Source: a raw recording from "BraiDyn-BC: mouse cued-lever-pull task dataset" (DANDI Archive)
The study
A shared dataset in which 25 water-restricted, head-fixed mice learned over 15 sessions to pull a lever with the right forelimb within 1 s of a tone and hold it for a water drop, during wide-field cortical calcium imaging. Rest and sensory stimulation under anaesthesia were also recorded.

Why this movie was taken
It is one recording of many, not chosen for what it shows. Awake female VGluT1-Cre::Ai162 mouse, 117 days old, training day 7; GCaMP6s in excitatory neurons reports population calcium, not single cells. Dorsal cortex through intact skull: olfactory bulbs top, visual cortex bottom, left hemisphere left. Left panel: blue-excited fluorescence. Right: blue minus violet dF/F against each pixel's 25th percentile in the clip, black -4.3%, white +25.5%; some vessel signal remains. 199 frames, 0.3 s apart, each averaging 9 raw frames; 0 to 59.4 s of a longer session. No spatial scale. Tones (0.2 s): 3.8, 11.1, 23.4, 29.0, 36.7, 43.1, 50.8, 57.1 s. Water: 4.4, 11.7, 29.6 s. Lever pulls: 4.0-6.2, 11.3-12.9, 17.4-18.4 (no tone), 23.6-24.5, 29.2-31.7, 36.9-38.2, 43.3, 43.9-45.8, 51.2-52.3 s; licking accompanies most pulls. The 57.1 s tone had no pull.

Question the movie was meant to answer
How does cortex-wide activity relate to tones, movement and reward during learning?

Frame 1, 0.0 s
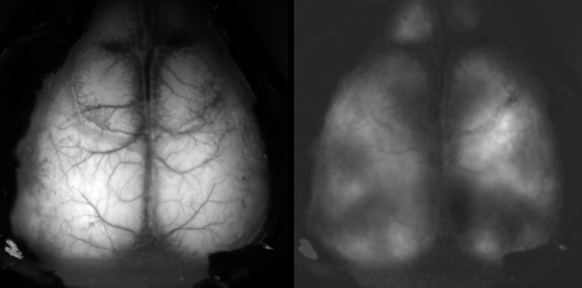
The dorsal cortex of this awake mouse is a sheet of linked areas: frontal motor cortex in front, limb, trunk and whisker somatosensory maps in the middle, retrosplenial cortex along the midline and visual cortex at the back, with the olfactory bulbs ahead. When excitatory neurons fire, calcium enters and GCaMP6s brightens, so each pixel pools many cell bodies and much neuropil, probably mostly from upper layers; the sensor's slow decay smears events over a second or so. Long-range and callosal axons normally couple areas within and across hemispheres. The task asks how a tone comes to recruit a right-forelimb pull, driven mainly by the left hemisphere, and how licking and water add to it.

No tone or logged pull has occurred in the clip yet, but the cortex is already active. Calcium is highest in right central sensorimotor cortex, probably including limb areas, at about 14-17% above reference against 9-10% in the matching left territory. Both posterior visual regions hold smaller patches and midline cortex is low. The left olfactory bulb exceeds the right, but the right bulb is only half as bright to begin with and its signal is damped, so this need not be a neural asymmetry. The right-sided bias could reflect an unlogged movement or touch of the left body, or spontaneous activity. The body-load sensor is almost silent over the first 2 s, so any large movement probably came before the clip; residual haemodynamic signal may contribute.

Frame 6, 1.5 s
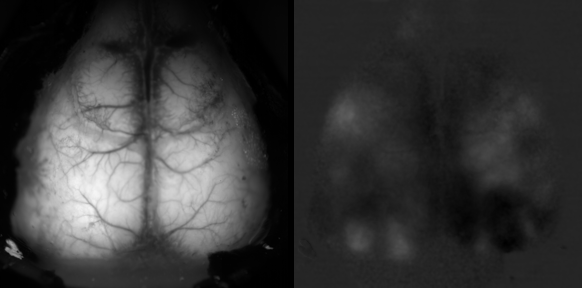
The cortex is coming down from the active state it was in when the clip opened, with no logged tone or pull to drive the change. Calcium falls steadily in place, without a travelling front. Right central sensorimotor cortex loses most of its excess within about 0.9 s, close to GCaMP6s's own decay, so its neurons had probably cut their firing around or before the first frame. This makes the right-sided bias a passing event rather than a standing asymmetry; its trigger remains unknown.

The decline is uneven. Left anterolateral sensorimotor cortex and two foci in left posterior, probably visual, cortex outlast their surroundings, suggesting continued local input. Right posterior cortex instead sinks below its reference level by 1.5 s, through reduced firing or perhaps uncorrected blood-volume change. The olfactory bulb signal also fades.

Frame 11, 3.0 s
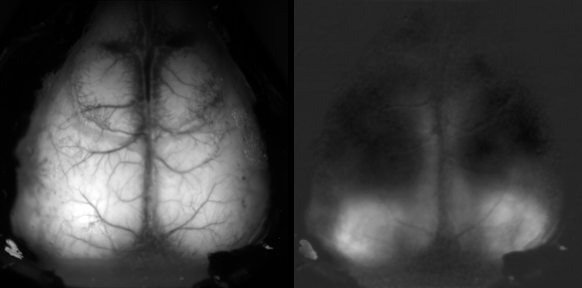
Visual cortex in both hemispheres switches on abruptly, about 1 s before the first tone and with no logged pull, while the body-load sensor shows the animal almost still. Activity had dwindled to weak patches in left lateral cortex, probably whisker area, and retrosplenial cortex. Between 2.4 and 2.7 s, excitatory neurons across both visual regions, including the previously depressed right side, raise their calcium almost simultaneously to about 14% above reference, and it stays high at 3.0 s. Such an abrupt, symmetrical onset suggests shared input through the thalamus, set off by a change in light, an eye movement or a spontaneous or arousal-linked event; saccades drive mouse primary visual cortex through the pulvinar even without retinal input (PMC9534749). Non-brain objects beside the skull brighten about a quarter as much, but limb cortex and the dark surround do not, so a general change in illumination is unlikely; the objects most simply catch scattered light from the nearby cortex.

Retrosplenial cortex begins to rise along the midline in the same step and strengthens by 3.0 s, after visual cortex, consistent with their known connections. Lateral sensorimotor cortex drops below reference on both sides, probably through reduced firing, though residual blood signal may contribute. The animal therefore approaches the tone with its sensorimotor network quiet.

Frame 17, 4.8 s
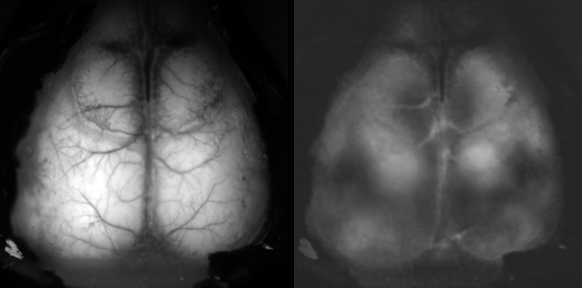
The cortex switches from a brief visual event to a task-linked sensorimotor state. Visual calcium collapses between 3.0 and 3.6 s, implying a short burst of firing, while retrosplenial cortex outlasts it slightly before fading too. Just after the 3.8 s tone, frontal cortex rises weakly on both sides at 3.9 s. Averaging within that frame could include the pull from 4.0 s, so this could be tone response, motor preparation or early movement.

By 4.2 s, with the pull under way, activity spreads across frontal and sensorimotor cortex and returns in posterolateral visual patches. Vessels along the midline brighten abruptly too, although the brain shifts sideways hardly at all, so a blood change or movement in depth probably adds to this jump. Paired central foci, probably hindlimb or trunk cortex, then grow through 4.8 s, slightly stronger on the right, while lateral, probably whisker, cortex stays relatively low. Because the activity is not confined to the left hemisphere, it probably reflects posture and licking as well as the right-forelimb pull. Water at 4.4 s follows the rise, so reward did not start it.

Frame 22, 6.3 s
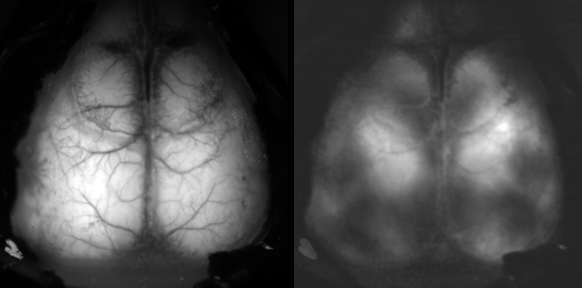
The sensorimotor cortex enters a second, stronger phase late in the pull. Calcium barely changes until 5.1 s, then climbs at 5.4-5.7 s as the paired central foci, probably hindlimb and trunk cortex, are joined by territory in front and to the side, probably forelimb cortex. The rise comes over 1 s after pull onset and about 1 s after water, so it cannot be the command that started the pull. Renewed firing during drinking, bracing or adjusting the limbs, with sensory feedback, is more likely; body load over 4-6 s is about twice the session average.

Both hemispheres participate, but the strongest focus is in right anterolateral cortex, opposite the non-pulling forelimb; left-limb use or posture could explain it, though this is a guess. Both sides ease only slightly by 6.3 s, just after lever return, with the right still higher. Midline vessels brighten further with the tissue at 5.4-5.7 s and dim only at 6.3 s, so blood or brain motion may add to the rise itself. The foci do not follow the vessels' shape and hold up as the vessels dim, which still favours a neural source for the sustained signal. Left visual cortex quiets, while right posteromedial cortex stays moderately active.

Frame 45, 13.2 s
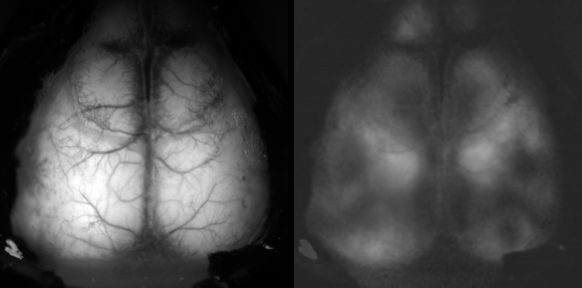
The cortex completes one full cycle, from engaged to quiet and back to engaged, and the second rewarded pull reproduces much of the first. Sensorimotor calcium peaks at 6.6-6.9 s, after the lever is back and lick contacts have stopped, and is still high at 7.5 s. This outlasts simple sensor decay, and body load is still above average, so firing probably continued with limb or postural adjustment. As it falls, both visual cortices fire in an abrupt burst at 8.4 s, rising to about 17% above reference and losing more than half of that by 8.7 s, with the body by then almost still. It recalls the burst at 2.7 s, and again no tone, lever or water event accompanies it. Frontal cortex is then below reference, and by 9.6 s most activity is gone, with lateral, probably whisker, cortex lowest.

Just before the 11.1 s tone, retrosplenial cortex and paired posterior patches are weakly active while the central limb or trunk foci are depressed, a pattern of quiet wakefulness. By 11.4-12.0 s, during the pull and spanning water delivery, frontal and sensorimotor cortex are active bilaterally. Midline vessels brighten again, pointing to movement-linked blood or brain-motion signal. By 13.2 s the vessel and frontal signals have faded, but the central foci persist, consistent with continued body feedback. The right anterolateral peak is much weaker this time, so it is probably not a fixed part of the pull.

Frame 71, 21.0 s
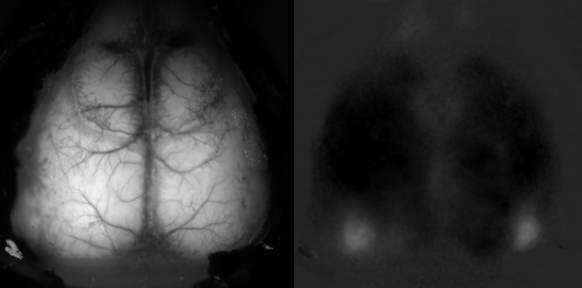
The cortex runs another engaged-to-quiet cycle, this time around a pull with no tone or water, so neither is needed for the bilateral movement pattern. The limb or trunk foci fade by 14.4 s, and visual cortex then brightens on both sides, peaking at 15.0 s at 9-10% above reference with the body still. By 15.9 s nearly all the cortex is below reference except a patch of right visual cortex. At 17.1 s, just before the pull, retrosplenial and medial frontal cortex are weakly active; retrosplenial activity also preceded the 11.1 s tone, so it may mark quiet wakefulness rather than a motor command.

During the pull, frontal and sensorimotor cortex become active on both sides and vessels brighten, as in rewarded pulls. Within half a second of lever return, visual cortex fires strongly in both hemispheres, peaking at 19.2 s at 21-23% above reference while sensorimotor cortex is still active. This burst overlaps the tail of the movement state, unlike those at 2.7 and 15.0 s, so visual and sensorimotor networks can be high together. It fades over the next second and shrinks by 21.0 s to paired lateral visual foci while sensorimotor cortex is strongly depressed. Both deep troughs come about 3 s after lever return, which suits reduced firing plus delayed, incompletely corrected blood inflow.

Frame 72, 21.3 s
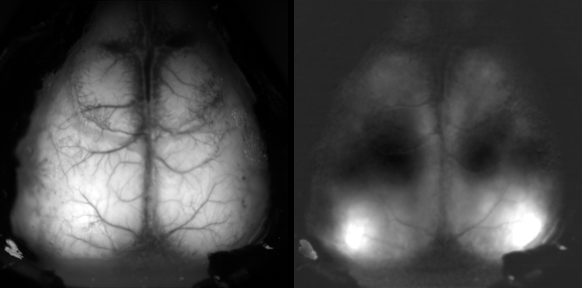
Visual cortex fires in another abrupt, bilateral burst, nearly 3 s after lever return and 2 s before the next tone, with the body almost still. Within 0.3 s the paired lateral visual foci, already weakly active at 21.0 s, reach or approach the top of the display range and calcium rises across surrounding visual cortex, slightly more extensively on the right. Retrosplenial and frontal cortex rise moderately in the same interval, so their order cannot be resolved. The central limb or trunk territory stays below reference, making a pull-like movement state unlikely.

The event resembles those at 2.7 and 8.4 s and follows the 19.2 s burst by only about 2 s, so shared visual input or an eye movement, acting through thalamic and then corticocortical routes, is again plausible, with arousal as an alternative. Vessels now stand out darker than the tissue between them, unlike during pulls, which favours GCaMP6s in neurons over a blood signal. Non-brain objects brighten too, by about a quarter as much, but the dark surround does not and limb cortex stays low, so they more likely catch scattered cortical light than report a change in illumination.

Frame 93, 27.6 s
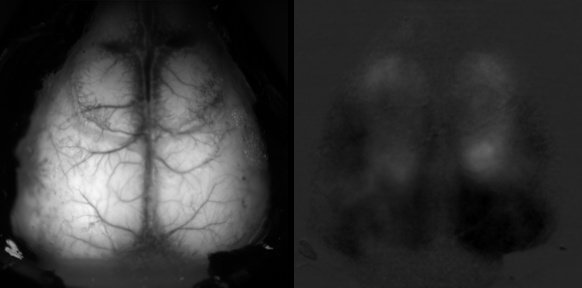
The cortex makes another pull without water, but this time firing winds down to a lasting focus instead of a general trough. The visual burst has mostly collapsed by 22.2 s. Frontal cortex, raised alongside it, sinks to reference by 22.8 s and is rising again by 23.1 s, before the 23.4 s tone, so the tone did not start that rise. By 24.6 s, just after lever return, frontal and sensorimotor cortex are active on both sides and midline vessels are bright, so reward is again unnecessary for this broad pattern.

Frontal cortex quiets first, falling below reference by 26.4 s, then recovers weakly at its anterior end by 27.6 s. Central limb or trunk foci and their lateral extensions outlast the first frontal fall around less active, probably whisker, cortex. The right focus persists at 27.6 s, 3 s after return and too long for sensor decay alone, so its neurons probably keep firing. Body load is by now very low, so a sustained left-body posture or a small local movement fits better than general movement. Right visual cortex is instead deeply depressed. This weakens my earlier idea of a common delayed blood response: the post-pull trough is neither uniform nor fixed in place, and probably follows local activity as well.

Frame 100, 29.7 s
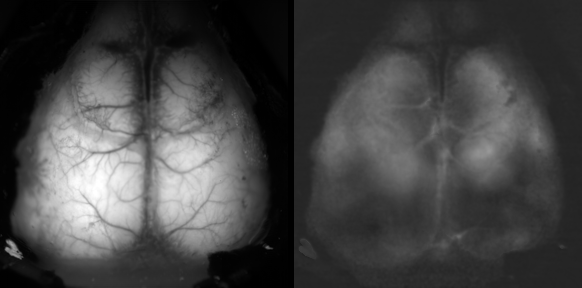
The cortex runs through its visual burst, a brief quiet and then a pull, passing from one state to the next within about 2 s. At 27.9 s visual cortex switches on in both hemispheres, including the right side that had been deeply depressed. The weak frontal activity strengthens and includes medial cortex by 28.2 s, while the persistent right limb or trunk focus fades. By 28.8 s visual calcium is below reference, losing most of its rise within 0.3 s, which is faster than GCaMP6s usually decays. Firing must have stopped abruptly, and a residual blood or small motion signal probably hastens the fall. Non-brain objects follow it at lower amplitude, most simply by catching scattered cortical light.

After the 29.0 s tone, frontal, limb and retrosplenial cortex rise by only 1-3% at 29.1 s, much as after the first tone; that frame also spans the pull onset at 29.2 s, so a tone response cannot be separated from movement. At 29.4 s midline vessels flare, too fast for ordinary dilation, and stay brighter than neighbouring tissue at 29.7 s. Bilateral frontal, lateral and limb or trunk territories strengthen meanwhile in a different spatial pattern, pointing to a separate neural signal. This began before water at 29.6 s, so movement and feedback are likelier drivers than reward.

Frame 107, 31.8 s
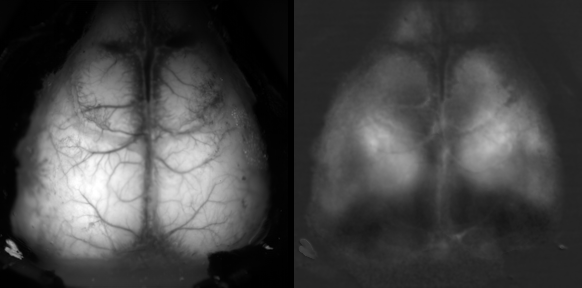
The sensorimotor cortex builds a sustained response through the rewarded pull, in two phases that spread from body to probable forelimb areas. The paired limb or trunk foci strengthen first, at 30.0-30.6 s, and ease slightly around 31.2 s. From 30.6 s the right focus extends anterolaterally, and by 31.2 s a separate left anterolateral focus, probably forelimb cortex, stands out. Both strengthen sharply around lever return at 31.7 s, so they report ongoing holding, release, drinking or sensory feedback better than pull initiation. A late phase also followed water in the first pull, but movement and reward overlap too closely to separate. The left focus fits right-forelimb use, while the right one suggests a two-sided postural component.

Midline vessels stay brighter than their surroundings throughout the pull, so blood or brain motion may add to the tissue signal. The foci have a different shape and climb again between 31.5 and 31.8 s as the vessels start to dim, which still supports a neural source. Frontal calcium partly subsides, and visual cortex sinks to or below reference before the lever returns, so such troughs need not follow a pull. Reduced visual firing is plausible, with residual blood signal as an alternative.

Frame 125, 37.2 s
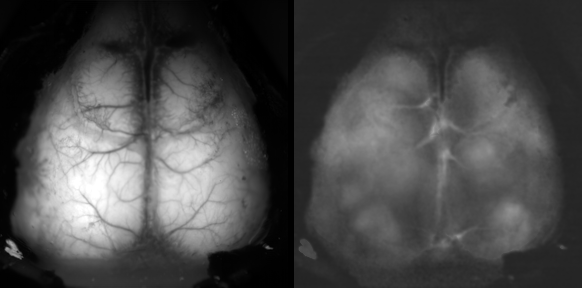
The cortex winds down from the rewarded pull, passes through a quiet state and re-engages for the next pull. Limb and anterolateral foci are still high at 32.7 s, a second after lever return, while midline vessels have already faded. Lick contacts ended with the lever return, so continued firing with posture, limb adjustment or swallowing is likelier than licking. The left olfactory bulb also brightens then, perhaps through sniffing. Frontal cortex falls before the foci, which are nearly gone by 34.5 s.

By 35.4 s lateral sensorimotor cortex is below reference on both sides while retrosplenial and right visual cortex are modestly active, the quiet pattern seen before earlier pulls. Frontal cortex is weakly raised by 36.3 s, before the 36.7 s tone, so this rise cannot be a tone response; anticipation or spontaneous activity is possible.

At 37.2 s, just into the pull, frontal and sensorimotor cortex and lateral visual foci are active bilaterally, with no water delivered. Midline vessels flare again, so brain motion or blood signal probably adds to the broad rise.

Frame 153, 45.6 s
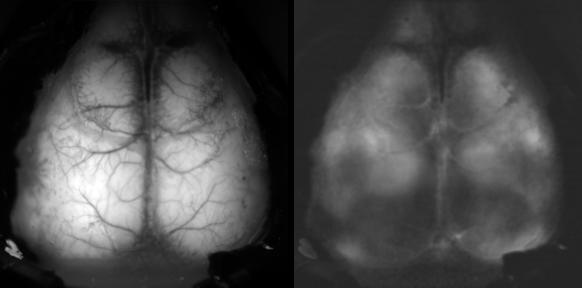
The cortex completes another cycle around two main pulls that earn no water, with visual activity rising after one and before the other. At 39.0-39.3 s, about 1 s after the first lever return, limb or trunk foci and anterolateral, probably forelimb, cortex are as strong as late in the pull, while midline vessels have faded. I had linked this late phase partly to water or drinking, but it evidently does not need reward; lick contacts have also stopped and body load is high, so limb adjustment or posture is the likelier source. Visual cortex joins from 38.7 s and stays raised until about 40.5 s, more strongly and longer on the left. The left olfactory bulb stays active to 40.8 s as frontal cortex quiets, perhaps through sniffing.

By 41.7 s nearly all cortex is below reference. Medial frontal and midline cortex recover by 42.6 s, before the 43.1 s tone, so the tone did not start that rise. At 43.2 s, just after tone onset and around a momentary lever touch, lateral visual cortex jumps abruptly, right more than left, and retrosplenial cortex peaks beside a darker midline vessel, favouring neural activity. A tone contribution to this step cannot be excluded, but similar visual bursts have come without any tone.

During the sustained pull from 43.9 s, activity moves to frontal and sensorimotor cortex on both sides. Lateral foci, perhaps forelimb or orofacial, peak near 44.7 s; limb activity persists at 45.6 s as vessels dim.

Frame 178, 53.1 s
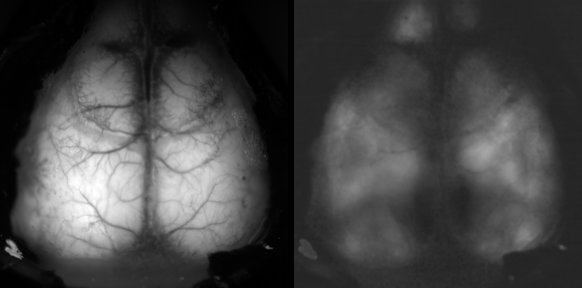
The cortex winds down, idles and re-engages for another pull without water, repeating the post-pull state on both sides of the pause. At 46.8 s, 1 s after lever return, limb or trunk foci persist while frontal cortex fades. By 48.0 s they barely exceed reference and posterior cortex is deeply depressed, so firing has probably fallen widely.

Retrosplenial and medial frontal cortex recover by 49.2 s, the quiet pattern seen before, while anterolateral cortex stays low and the body is almost still. A compact right lateral focus appears and peaks near 49.8 s, then weakens as a similar one grows at roughly the mirror site on the left, which by 50.7 s is the brighter of the two. Activity thus passes from one hemisphere to the other over about a second. These may be whisker-map or adjacent association neurons responding to whisking or touch. Both foci are present before the 50.8 s tone, so sound did not start them.

During the pull, frontal and sensorimotor cortex and midline vessels brighten on both sides. Visual cortex flares briefly around 52.5 s, mainly at its right lateral edge, just after lever return. By 53.1 s the vessels have faded and the right limb focus remains strongest. The left olfactory bulb brightens at both 46.8 and 53.1 s, as after earlier pulls, so this late response does not require water; sniffing remains a guess.

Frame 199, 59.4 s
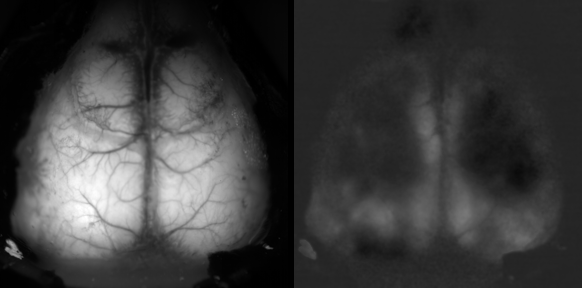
The cortex hears this tone without entering the pull state, so sound alone does not recruit the broad sensorimotor pattern here, though this is only one missed trial. The limb or trunk foci from the last pull fade by 54.0 s while retrosplenial cortex becomes depressed. Visual cortex then bursts twice on both sides, although the body-load sensor is almost silent: first at 55.2 s, at about 19% above reference, then at 56.7 s at 22-25%, the most extensive visual burst of the clip. The right visual focus bridges the two, still active at 56.4 s. Limb cortex and the dark surround hardly change with these bursts, which favours local firing over a change in illumination.

The second burst peaks just before the 57.1 s tone and is already decaying by 57.3 s, so the tone did not start it. It may instead have left the animal poorly placed to respond, though one trial cannot show this. Retrosplenial and weak frontal activity peak at 57.3 s beside dark midline vessels, and a small tone contribution to these is possible. Without a pull there is no vessel flare, which supports movement as its source. Lateral sensorimotor and left visual cortex are deeply depressed by 58.2 s. By 59.4 s retrosplenial and medial frontal cortex are active again, most like the quiet state between pulls, perhaps reflecting disengagement. The deep trough therefore does not require a recent pull.

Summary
The dorsal cortex of this mouse switches between a movement-linked state and a quieter one, as excitatory neurons in linked areas of both hemispheres raise and lower their calcium together. Around each sustained pull, frontal and sensorimotor cortex become active on both sides. Probable limb or trunk areas often outlast frontal cortex and lever return, as in the strong late phase at 5.4-7.5 s and the persistent right focus at 27.6 s. The kymograph through right sensorimotor cortex shows this as eight bands, starting near 4, 11, 17, 24, 29, 37, 44 and 51 s. Between pulls, sensorimotor calcium often falls below reference while retrosplenial and medial frontal cortex become weakly active (10-11, 35.4, 49.2 and 59.4 s). Visual cortex follows its own timetable: it brightens abruptly on both sides at 2.7, 8.4, 15.0, 19.2, 21.3, 28.2, 55.2 and 56.7 s, with a more right-sided event at 43.2 s and a slower left-weighted one at 39-40 s. Midline vessels brighten at pull onset, stay bright through the pull and dim around lever return, so part of the broad pull signal is probably blood or brain motion.

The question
This movie answers the question partly. Movement is the clearest correlate: in 2 s bins, limb and frontal calcium follow the body-load sensor closely (correlation 0.83-0.87) while lateral visual calcium barely does (0.06-0.16). Bilateral sensorimotor activity accompanies the pull without a tone (18.3 s) and the pulls without water (24.6, 37.2-39.3, 44.7 and 51-53 s). The tone at 57.1 s, without a pull, does not produce it (57.3-59.4 s), although that is a single miss; in this mouse on day 13, one miss was followed by frontal and visual activity and a limb-cortex rise of about 7%, against 11-19% around sustained pulls. A tone response is not separable, because pulls usually follow within about 0.3 s and some rises precede tones. Water is not required, and the late phase continues after lick contacts stop (6.6-7.5, 32.7 and 39.0-39.3 s), so posture or limb adjustment explains it better than drinking. Licking accompanies most pulls, so it cannot be separated from limb movement within them. Learning is not addressed: this is one minute from one day.

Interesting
1. Visual cortex brightens almost simultaneously in both hemispheres, mostly between pulls and often with the body still (21.3 and 56.7 s are clearest). The same mouse shows about eleven such bursts in a minute of rest without tones or rewards, so they do not need the task. Eye movements, a change in visual input or a spontaneous arousal event could drive them; saccades alone can drive mouse visual cortex (PMC9534749). I am fairly confident that they are largely neural, because limb cortex and the dark surround do not brighten with the isolated ones, and nearby non-brain objects brighten about a quarter as much, as scattered light would. Eye video, recording in darkness and the separate violet channel would test it.

2. The right hemisphere, opposite the non-pulling forelimb, holds the strongest late focus at 6.3 s and a lasting one at 27.6 s, when body load is low. Left-limb bracing or posture could explain this. The pattern is clear but varies between pulls; the cause is a guess. Limb video or bilateral electromyography, with mapped limb areas, would test it.

3. Retrosplenial and medial frontal cortex rise while lateral sensorimotor cortex is low (59.4 s). This may be a quiet or disengaged state; confidence is low to moderate, since the reference is relative and blood correction imperfect. Pupil and whisker tracking across the full session, with a calcium-insensitive fluorophore control, would test it.

